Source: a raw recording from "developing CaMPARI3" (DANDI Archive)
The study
CaMPARI is a fluorescent calcium sensor that violet light converts permanently from green to red while calcium is high. It also dims reversibly on binding calcium, the opposite sign to GCaMP. CaMPARI1 and candidate variants were expressed in mice with viral vectors and compared by two-photon imaging of the living visual cortex.

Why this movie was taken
One of many recordings made to compare variants. Mouse phpV14-4 (P60) expresses CaMPARI1 variant 14 after retro-orbital injection of a PHP.N-capsid virus. Visual cortex, 60 µm deep by the recording's name, 950 nm excitation, during visual stimulation (type and timing not stored). Left: fluorescence, darker when calcium rises. Right: same area, the fall below each pixel's 85th percentile in this clip, in noise units, white for more dimming. Excerpt of 59.6 s, 150 frames, each averaging 12 raw frames (about 0.4 s), smoothed; a 172 x 172 px crop of a 512 x 512 field, enlarged 2-fold, placed using the authors' traces, not at random. No scale; orientation may be rotated or mirrored. Motion and bleaching are uncorrected; flickering mottle is noise, and movement, bleaching, stray light or vessel shadows can also show.

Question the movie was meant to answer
Does this variant's fluorescence report calcium changes in the visual cortex during visual stimulation, and if so where and when?

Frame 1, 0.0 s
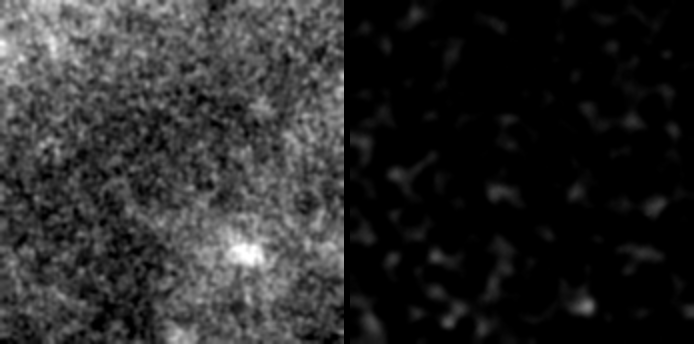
At 60 µm the imaging plane probably lies in layer 1 of the mouse visual cortex, where cell bodies are few and the apical dendrite tufts of deeper pyramidal neurons meet long-range axons and local inhibitory axons. When visual drive makes these neurons fire, voltage-gated channels, and NMDA receptors at synapses, let calcium into the processes, and pumps and exchangers clear it over tenths of a second to seconds. CaMPARI1 variant 14 binds that calcium and dims, so activity should appear as a transient loss of fluorescence that recovers as calcium is cleared. The test is whether this variant dims visibly during visual stimulation, and whether single processes or the whole neuropil respond.

The tissue now looks close to its resting, low-calcium state. Sensor fluorescence forms a diffuse felt, as expected of fine processes too thin to resolve, with one compact bright structure that could be a small soma, a thick dendrite cut across or a strongly expressing process. The darker central zone could reflect sparse expression or a vessel's shadow. The dimming map holds only weak scattered patches, the strongest near but not on the bright structure, all compatible with noise; nothing yet shows coordinated calcium entry.

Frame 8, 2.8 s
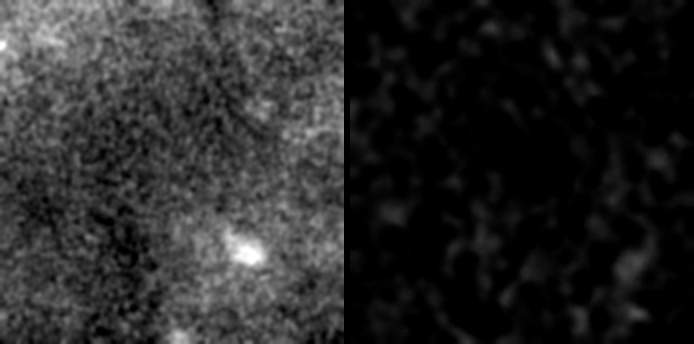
The neurons show no clear calcium response in these three seconds, although the tissue as a whole dims slightly at the end. The compact bright structure keeps its fluorescence, so whatever it is, it has not taken up enough calcium to dim the sensor visibly. The dimming map grows quieter until about 1.6 s, then faint patches return, the broadest in the neuropil beside that structure. They are no stronger than the scattered patches at the start, and smoothing alone could carry them across neighbouring frames, so weak local calcium entry remains only a possibility.

The average fluorescence falls by about 2 to 3% by 2.8 s, once an estimated detector offset is allowed for. Many tuft dendrites and axons loading a little calcium could do this, but so could wider vessels absorbing more light. The cortex does not shift sideways measurably, so lateral movement is an unlikely cause; a small change in depth is harder to exclude. A small rounded profile, perhaps a process or weakly labelled soma, stands out faintly in the neuropil, with contrast changes no larger than noise.

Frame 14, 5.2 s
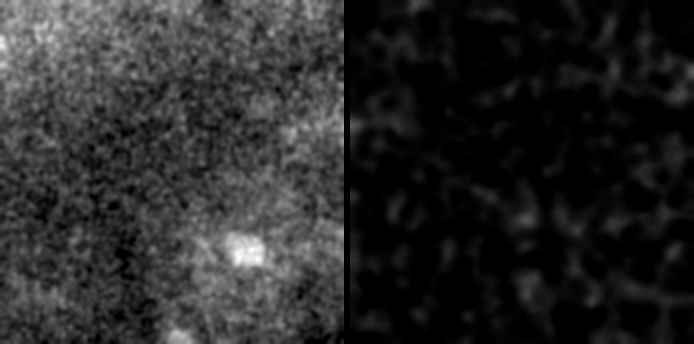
The neurons still give no convincing local calcium response, but the neuropil begins to dim together at the end. The patch beside the bright structure fades between 2.8 and 3.6 s as the tissue around it brightens. Clearance of a small calcium rise could take that long, but the patch never rose above the scattered background, so it does not establish activity. The map is quietest around 3.6 to 4.0 s, then weak patches spread across separate parts of the neuropil by 5.2 s, when average fluorescence is nearly 4% down. Shared visual or arousal-related input could depolarise many processes together, yet wider blood vessels or a slight shift in depth would also dim them together.

Sideways movement has little support: the tissue stays in register while it dims. The bright structure looks blockier at 4.8 to 5.2 s, but its outline varies no more than noise predicts, and so far it has lost little fluorescence itself.

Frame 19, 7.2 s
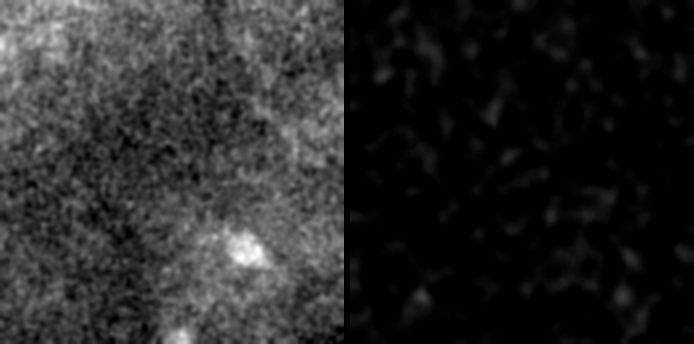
The neuropil's widespread dimming peaks around 5.6 s, then fades to scattered specks by 6.4 to 6.8 s, so the sensor across much of the tissue returns close to its brightest state. The average fall is about 4%, clear when the tissue is taken together even though each patch is near noise. A small shared calcium rise, cleared by pumps and exchangers within about a second, could follow this course. So could a brief widening of blood vessels, which darkens even a calcium-insensitive protein in this cortex (PMC12119086), so calcium entry is not established.

The compact bright structure dims along with the tissue, by about 5% at 6.0 s, and recovers by 6.8 s. It does not stand out beyond its surroundings, so it shows no separate calcium response. The tissue stays in register throughout, which argues against sideways drift, though a small change in depth remains possible.

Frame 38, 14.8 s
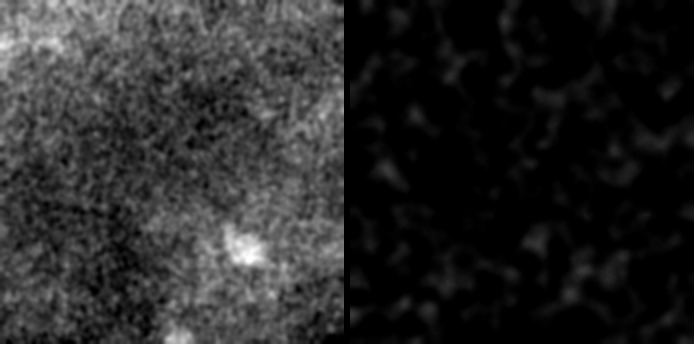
The neuropil spends most of this interval near its low-calcium baseline, with the sensor close to its brightest at 8.4 and 11.2 s and only weak, shifting patches at 9.6 and 12.4 s. Between about 12.8 and 14.4 s it dims by roughly 3% across much of the tissue, and this has thinned by 14.8 s. This resembles the episode near 5.6 s. Tuft dendrites and axons sharing a visual or arousal-related input could take up a little calcium together and clear it within a second or two. However, individual patches do not hold their positions and trace no process, vessel widening could dim everything alike, and two episodes without stimulus times cannot show a response.

The compact bright structure and the one at the lower edge dip by only a few per cent, no more than their own noise and the fall around them allow, so neither shows a separate calcium rise. The outline of the first wavers during quiet periods too, as noise alone would make it.

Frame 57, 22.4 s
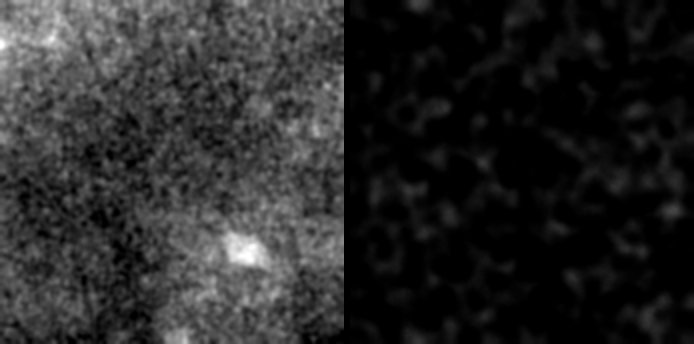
The neuropil stays near its low-calcium baseline for most of this interval, then begins to dim across much of the tissue, reaching about 3% at 22.4 s. From 16.0 to 21.2 s only weak patches appear. The broadest, beside the small rounded profile at 16.0 s, is gone by 17.2 s and cannot be told from noise.

The dimming at 22.4 s resembles the episodes near 5.6 and 13.6 s, so the three fall roughly 8 to 9 s apart. A repeated visual stimulus could produce that spacing: related work on this cortex used 4 s of grey screen followed by 4 s of moving grating (PMC4846379). That it was used here is a guess, since the stimulus times are unknown. Such drive could load many tuft dendrites and axons with calcium, but gratings also dim calcium-insensitive GFP in this cortex, an effect attributed largely to vessel widening (PMC12119086).

The compact bright structure remains bright at 22.4 s, showing no detectable calcium rise. The rounded profile is clearest at 18.4 s and stays in one place, so it is probably a real, weakly labelled process or small soma, but its changing contrast tracks no clear dimming.

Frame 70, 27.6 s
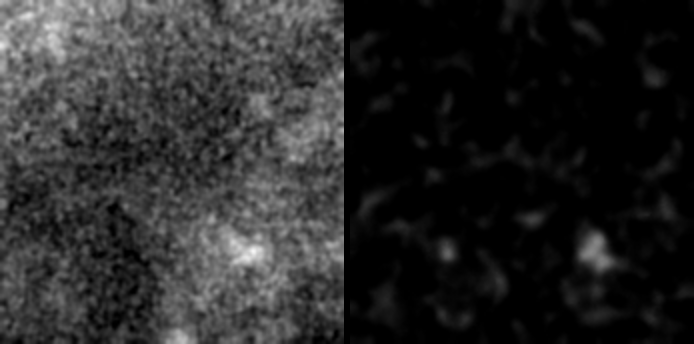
The compact bright structure now gives the movie's first localised candidate calcium response. It is bright to 26.4 s, slightly lower by 26.8 s, and by 27.6 s has lost about 13% of its fluorescence, allowing for an estimated detector offset, with the strongest dimming so far lying directly on it. If this is a soma or thick dendrite, a burst of spikes or a dendritic calcium event could open voltage-gated channels and load the sensor within the second or so this took. In other work, visually driven cell bodies in this cortex dimmed CaMPARI1 by a median of about 10% (PMC9871923), so the size is plausible.

Movement is a weaker rival: the surrounding tissue stays in register and keeps its pattern, and the bright structure at the lower edge and the rounded profile show no matching loss. A depth change affecting this structure alone is hard to exclude. A second, weaker spot in the dark zone belongs to no visible process.

The widespread neuropil dimming deepens to nearly 4% at 23.2 s, persists to about 24.0 s and is gone by 26.0 s. The tissue is near its brightest as the structure begins to dim, so this event is separate from it.

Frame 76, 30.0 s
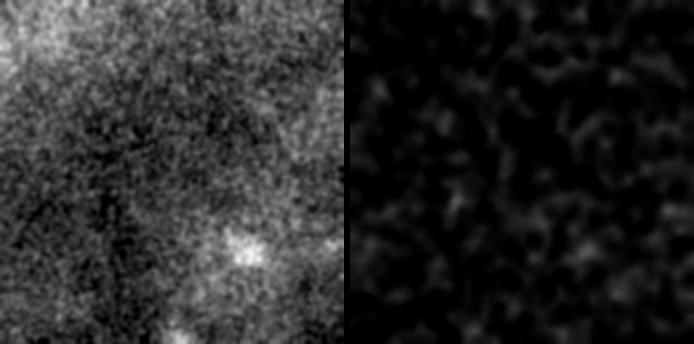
The compact bright structure begins to recover from its dimming, as expected if a calcium rise is being cleared. Its loss is deepest at 28.0 s, about 14%, and shrinks steadily from 28.4 s to about 7% by 30.0 s. Part of what remains then is shared with the tissue around it: relative to the neuropil, about a quarter of the loss is left. Onset within about a second followed by a decline over roughly 2 s suits rapid entry through voltage-gated channels, then slower pumping and calcium release from the sensor. This strengthens the calcium reading, although it remains one event and could be a soma or a thick dendrite.

Movement finds little support, since the tissue stays in register and the rest of the labelled pattern is preserved. A curved rim of dimming around a neuropil patch and a streak along a thin dark line appear from 28.0 s, but faintly. A neuropil patch beside the structure also dims, peaking near 28.4 s, perhaps in connected processes or within a shallow fall of about 3% across the whole tissue at that time.

By 30.0 s widespread dimming is spreading again, about 8 s after 22.4 s, which fits the suggested recurrence.

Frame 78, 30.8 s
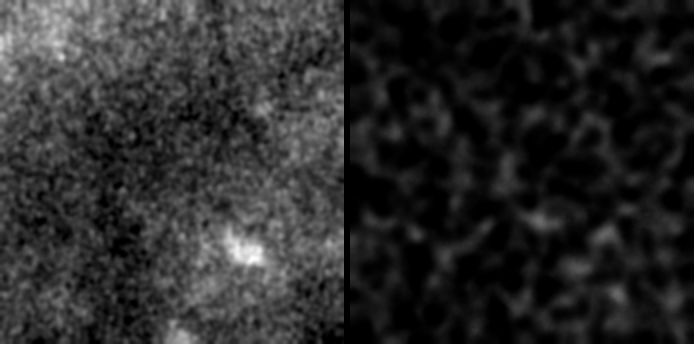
The neuropil dims strongly for this tissue: average fluorescence falls from about 4% below baseline at 30.0 s to 6% at 30.4 to 30.8 s, the deepest widespread dimming so far. The brighter neuropil loses more light than the dark zone, roughly in proportion to its fluorescence. That suits many tuft dendrites and axons sharing a calcium rise, but it equally suits wider vessels absorbing light; a uniform loss of stray light fits less well. It continues the possible 8 s recurrence, but without stimulus times this cannot be called a visual response.

The compact bright structure has recovered most of its own loss by 30.4 s, relative to the tissue around it, so pumps and exchangers could have cleared most of its calcium in about 3 s. Its absolute fluorescence holds about 7% below baseline, because the widespread dimming now overlaps the end of the event. Two dim patches beside its core at 30.8 s, and two spots in the neuropil on either side, follow no visible process and are as likely to be noise as new calcium entry. The structure at the lower edge dims about as much as its surroundings.

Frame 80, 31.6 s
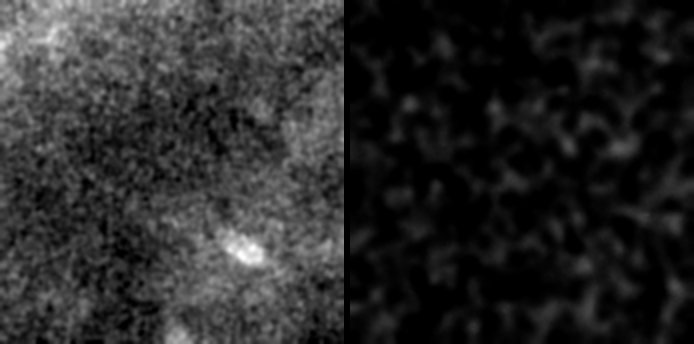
The neuropil stays dimmed, having only begun to recover: average fluorescence is about 4.5% below baseline at 31.2 and 31.6 s, against 6% at 30.8 s. If tuft dendrites and axons did share a calcium rise, about three quarters of the sensor's dimming still remains, so either calcium stays raised or the sensor releases it slowly. A lasting widening of vessels would also hold the tissue dim, and blood volume normally changes over seconds. The course is longer than that of the brief episode near 5.6 s.

The compact bright structure brightens slowly with the tissue and shows no renewed calcium rise. The two patches beside it persist at 31.2 s and largely fade by 31.6 s without tracing its outline, which favours noise over calcium entry. A weak new patch near the rounded profile follows no visible process, so it is probably noise too. The structure at the lower edge dims about as much as its surroundings, and the 27.6 s event remains the only localised candidate response.

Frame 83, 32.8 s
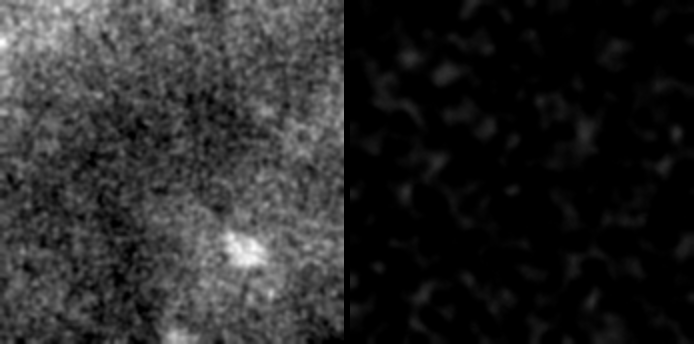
The neuropil settles to its low-calcium baseline. Dimming holds at about 4.5% until 32.0 s, thins at 32.4 s and is mostly gone by 32.8 s, when average fluorescence is within about 1.5% of its brightest. If tuft dendrites and axons shared a calcium rise around 30 s, pumps and exchangers have now cleared it. The plateau and fade over roughly two seconds would suit that, but so would vessels narrowing again. The patch near the rounded profile lasts to 32.0 s and is gone by 32.4 s without outlining a process, so it still looks like noise.

The compact bright structure completes its recovery with the tissue, returning to within about 2% of baseline by 32.8 s. It shows no new calcium rise. The structure at the lower edge also brightens as the widespread dimming lifts.

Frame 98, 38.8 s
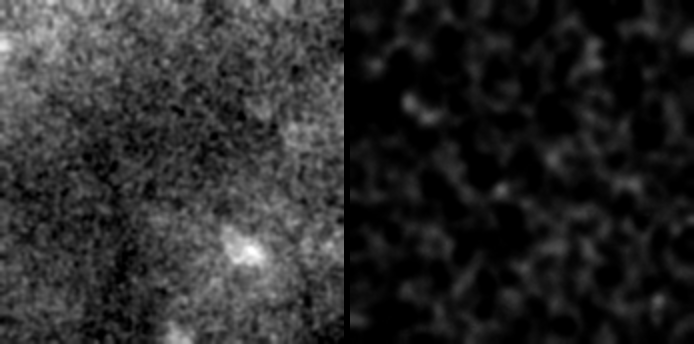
The neuropil rests near its low-calcium baseline from 33.6 to 37.6 s, then dims across nearly the whole area, by about 5% at 38.8 s. This is the fifth such episode, after those near 5.6, 13.6, 22.4 and 30 s, so the 8 to 9 s recurrence now looks more regular than chance noise would suggest. A repeated stimulus could produce it by driving small calcium rises in many tuft dendrites and axons together.

The spread of the dimming does not decide the cause. It reaches the dark zone as well as brighter neuropil, but that zone still holds sensor, and the brighter tissue loses more light, roughly in proportion to its fluorescence. That pattern suits a shared calcium rise or absorption by wider vessels better than a uniform drop in light leaking from the stimulus screen. In other work, gratings dimmed calcium-insensitive GFP in this cortex, largely through vessel widening (PMC12119086), so the vascular reading is strong. A curved spot at the edge of the dark zone is the strongest, but follows no visible process.

The compact bright structure dims by about 7%, along with its surroundings and with little focal excess, so its 27.6 s event has not clearly recurred.

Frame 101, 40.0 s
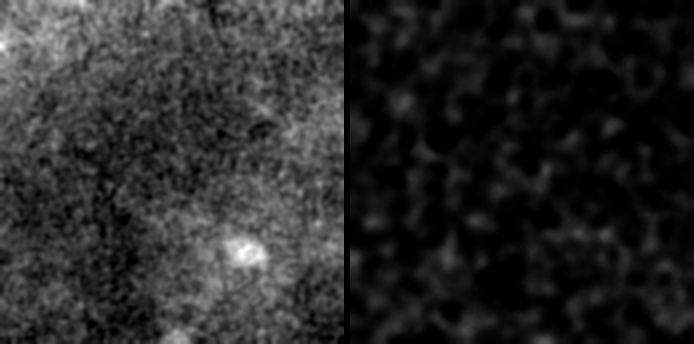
The neuropil dims further before it starts to recover: average fluorescence reaches its lowest of the movie so far at 39.2 s, nearly 7% down, stays 6% down at 39.6 s and is still 5% down at 40.0 s. If tuft dendrites and axons shared a calcium rise, most of it has yet to be cleared. Wider vessels would also keep the tissue dim for this long. No labelled process carries the signal: the curved spot at the edge of the dark zone weakens, while a spot in the neuropil below the rounded profile is clearest at 39.2 to 39.6 s and then fades, staying too weak to assign.

The compact bright structure dims by about 8% at 39.2 s and has begun to brighten by 40.0 s. This is its second-largest loss, but the neuropil around it falls just as far in proportion, so it shows no clear calcium rise of its own. The tissue stays in register, which argues against sideways movement; a shift in depth is not excluded.

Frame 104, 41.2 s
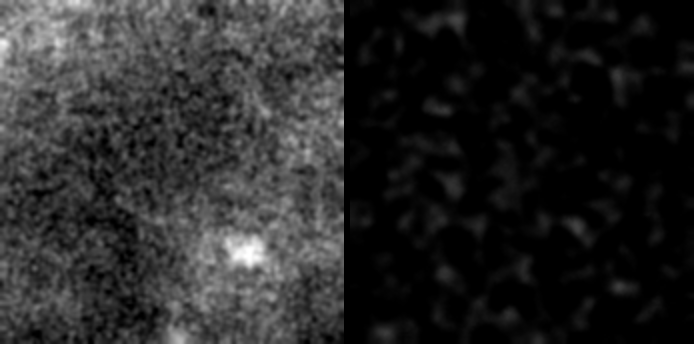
The neuropil returns most of the way to its low-calcium baseline as the episode near 39.2 s fades. Dimming still spreads across the tissue at 40.0 s, about 5% deep, thins at 40.4 s, and leaves only sparse, weak patches by 40.8 to 41.2 s, when average fluorescence is about 2% down. Pumps and exchangers clearing a shared calcium rise from tuft dendrites and axons could give this roughly 2 s decline, but so could vessels narrowing again.

The compact bright structure recovers with the tissue, to within about 1% of its baseline by 41.2 s. A weak patch at its upper margin from 40.4 s spares its core, so it probably reflects noise rather than calcium entry. The structure at the lower edge is still dim at 40.8 to 41.2 s, but it is small, cut by the edge of the view and too noisy to show that it recovers later than the rest.

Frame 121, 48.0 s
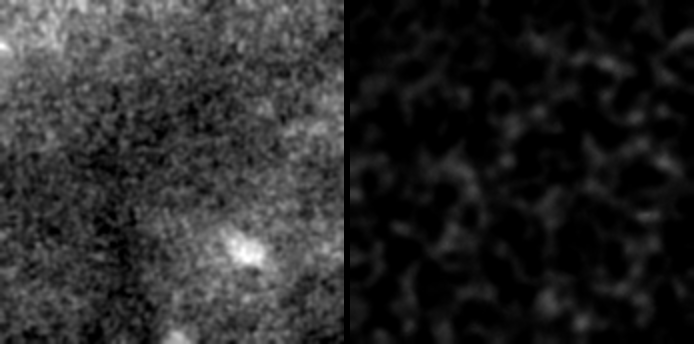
The neuropil stays near its low-calcium baseline until 46.8 s, apart from a shallow dip of 2 to 3% near 45.2 s, with the map quietest at 43.6 and 46.8 s. It then dims by about 4% across much of the area by 48.0 s. This sixth episode comes about 9 s after the last, so the recurrence holds, although the spacing is only roughly regular. Repeated visual drive could load many tuft dendrites and axons with a little calcium within the 1.2 s or less this took.

The distribution does not favour that reading this time. A calcium signal should remove more light where the sensor is plentiful, yet the dark zone and the brightest neuropil lose nearly equal amounts, and the compact bright structure dims by only about 2%. A small fall in stray light could look like this, and vessel widening or a change in depth remains possible.

The rounded profile, clearest at 46.8 s, loses contrast by 48.0 s, but it has fluctuated during quiet periods too and carries no distinct dimming. The 27.6 s event remains the only localised candidate.

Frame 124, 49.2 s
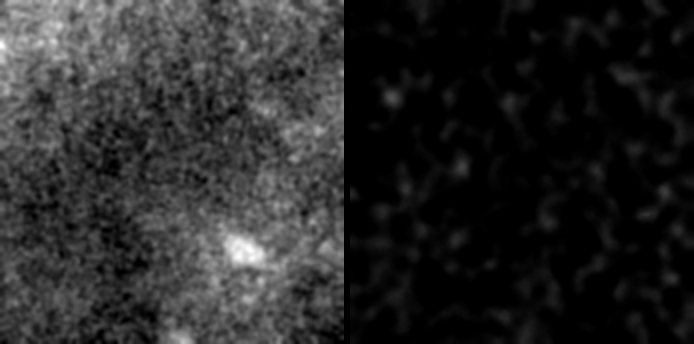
The neuropil returns part of the way to its low-calcium baseline as the sixth episode fades. The dimming, widespread and about 4% deep at 48.0 s, has roughly halved by 48.8 s and leaves scattered weak patches at 49.2 s, when average fluorescence is still about 2% down. Pumps and exchangers could clear a small shared calcium rise from tuft dendrites and axons in about a second, as in the earliest episode. But the recovery is as diffuse as the onset, with the dark zone and brighter neuropil recovering together, so vessel narrowing or a change in stray light explains it equally well.

The few spots that remain do not mark active processes. One in the dark zone lasts from 48.4 to 49.2 s but lies on no visible dendrite or soma, and smoothing can carry noise that long. The compact bright structure stays within about 3% of its baseline with no focal dimming, so it again shows no detectable calcium rise during a widespread episode.

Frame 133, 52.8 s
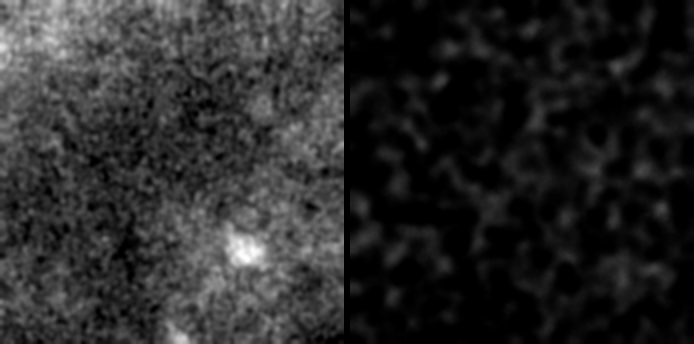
The neuropil dims by about 4.5% across most of the area by 52.8 s, after resting closest to its low-calcium baseline at 51.2 to 51.6 s and beginning to fall at 52.0 s. This comes about 5 s after the 48.0 s episode, sooner than the 8 to 9 s recurrence would predict. Either the rhythm is loose or this onset has another cause, so the guess of a repeated stimulus is less secure for the moment.

The cause remains open. Shared calcium entry into tuft dendrites and axons could darken the dark zone and the brighter neuropil by similar fractions, as seen here, and so could absorption by wider vessels. Sideways movement is unlikely, because the tissue stays in register. The rounded profile regains contrast by 52.8 s while a neighbouring neuropil patch fades into its surroundings, but such changes are about as large as noise elsewhere in the tissue.

The compact bright structure falls by about 3%, less than its surroundings, with no detectable calcium rise of its own.

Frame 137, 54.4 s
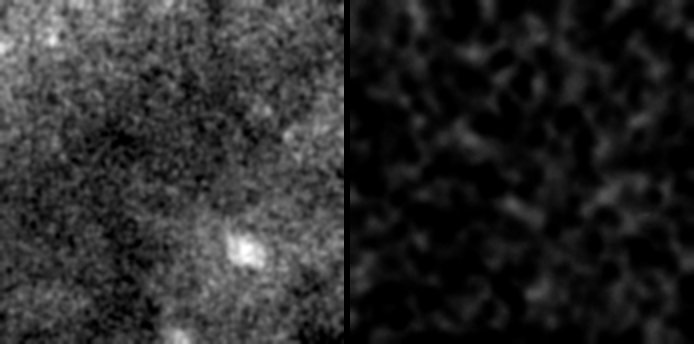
The neuropil does not settle back to its low-calcium baseline: dimming holds at about 4% at 53.2 to 53.6 s, then deepens to between 5 and 6% by 54.4 s. Renewed input could keep calcium raised in many tuft dendrites and axons, but a sustained widening of vessels would darken the dark zone and the brighter neuropil together in the same way. The 52.8 s dimming now looks like the start of a longer, uneven phase rather than a separate brief episode. Counted to its deeper part, the gap since 48.0 s is at least 6 s, closer to the suggested recurrence than the onset at 52.8 s implied.

A faint streak below the rounded profile persists from 53.2 s, with a broader patch below it strongest around 54.0 s. An active dendrite could give such a line, but no labelled process follows it and it is no stronger than spots elsewhere, so it is more likely noise.

The compact bright structure dims by 3 to 4%, no more than the tissue around it, showing no calcium rise of its own.

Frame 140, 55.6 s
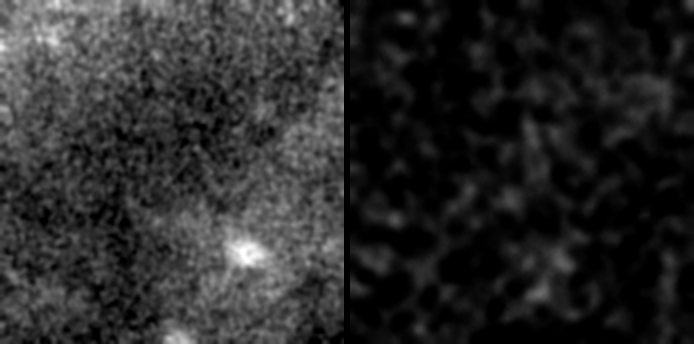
The neuropil reaches the deepest part of this dim phase at 54.8 to 55.2 s, almost 6% below baseline, and has only begun to recover by 55.6 s. The deep part comes about 7 s after the 48.0 s episode, so a loose 8 s rhythm survives. Shared calcium entry or wider vessels could each keep the dark zone and the brighter neuropil dim by about the same fraction.

Within this, the dimming looks strongest in a few patches between the compact bright structure and the one at the lower edge. One spot there persists from 54.4 s, and a second patch beside it builds from 54.8 s and is clearest by 55.2 to 55.6 s. Local input to tuft dendrites or axons could keep calcium raised for a second like this, and the patches do lie in labelled neuropil. But they follow no visible process, are no stronger than isolated spots that come and go elsewhere, and smoothing can prolong noise. The streak and broad patch noted at 54.4 s fade by 55.2 s, so neither marks a sustained response.

The compact bright structure is only about 3% down, less than its surroundings, showing no calcium rise of its own.

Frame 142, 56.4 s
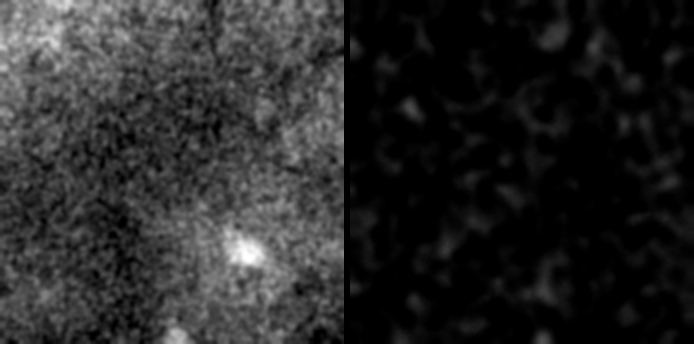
The neuropil moves back toward its low-calcium baseline, ending the deepest part of the dim phase that began near 52.4 s. The widespread dimming eases from about 5% at 55.6 s to 4% at 56.0 s and 2.5% at 56.4 s, in the dark zone as well as in brighter neuropil. Pumps and exchangers could clear a shared calcium rise from tuft dendrites and axons this fast, but narrowing vessels would also brighten the tissue everywhere by a similar fraction, so the recovery does not separate the two.

The patch between the compact bright structure and the one at the lower edge outlasts most others, yet weakens steadily without tracing a process, so local activity there remains unproven. Two small new spots in the neuropil far from it are no stronger than noise.

The compact bright structure stays within about 3% of its baseline throughout, with no detectable calcium rise. The tissue keeps in register as it brightens, so sideways movement does not explain the recovery.

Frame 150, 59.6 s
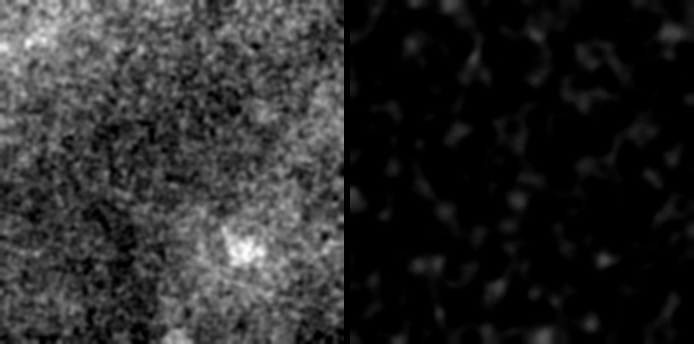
The neuropil ends the clip near its low-calcium baseline, after one more shallow dip of about 3% at 57.6 to 58.0 s, when weak patches spread across separate areas. They thin by 59.2 s. Scattered spots at 59.6 s trace no process and coincide with a grainier image, probably because smoothing has fewer frames to average at the clip's end.

The compact bright structure remains bright but its outline becomes ragged, and a small weak dim spot appears at its margin from 59.2 s. A second calcium rise should dim its core as at 27.6 s, so noise is likelier.

Over the minute, the one clear localised candidate response is this structure's reversible 14% dimming at 27.6 to 28.0 s, which fits calcium entry and clearance but did not recur. The diffuse episodes, 3 to 7% deep, mostly followed a loose 8 s rhythm and scaled roughly with labelling. That fits the 4 s grey and 4 s grating cycle used in related work (PMC4846379), but gratings also dim calcium-insensitive GFP in this cortex (PMC12119086). Without stimulus times or such a control, this excerpt does not show that variant 14 reports visual responses.

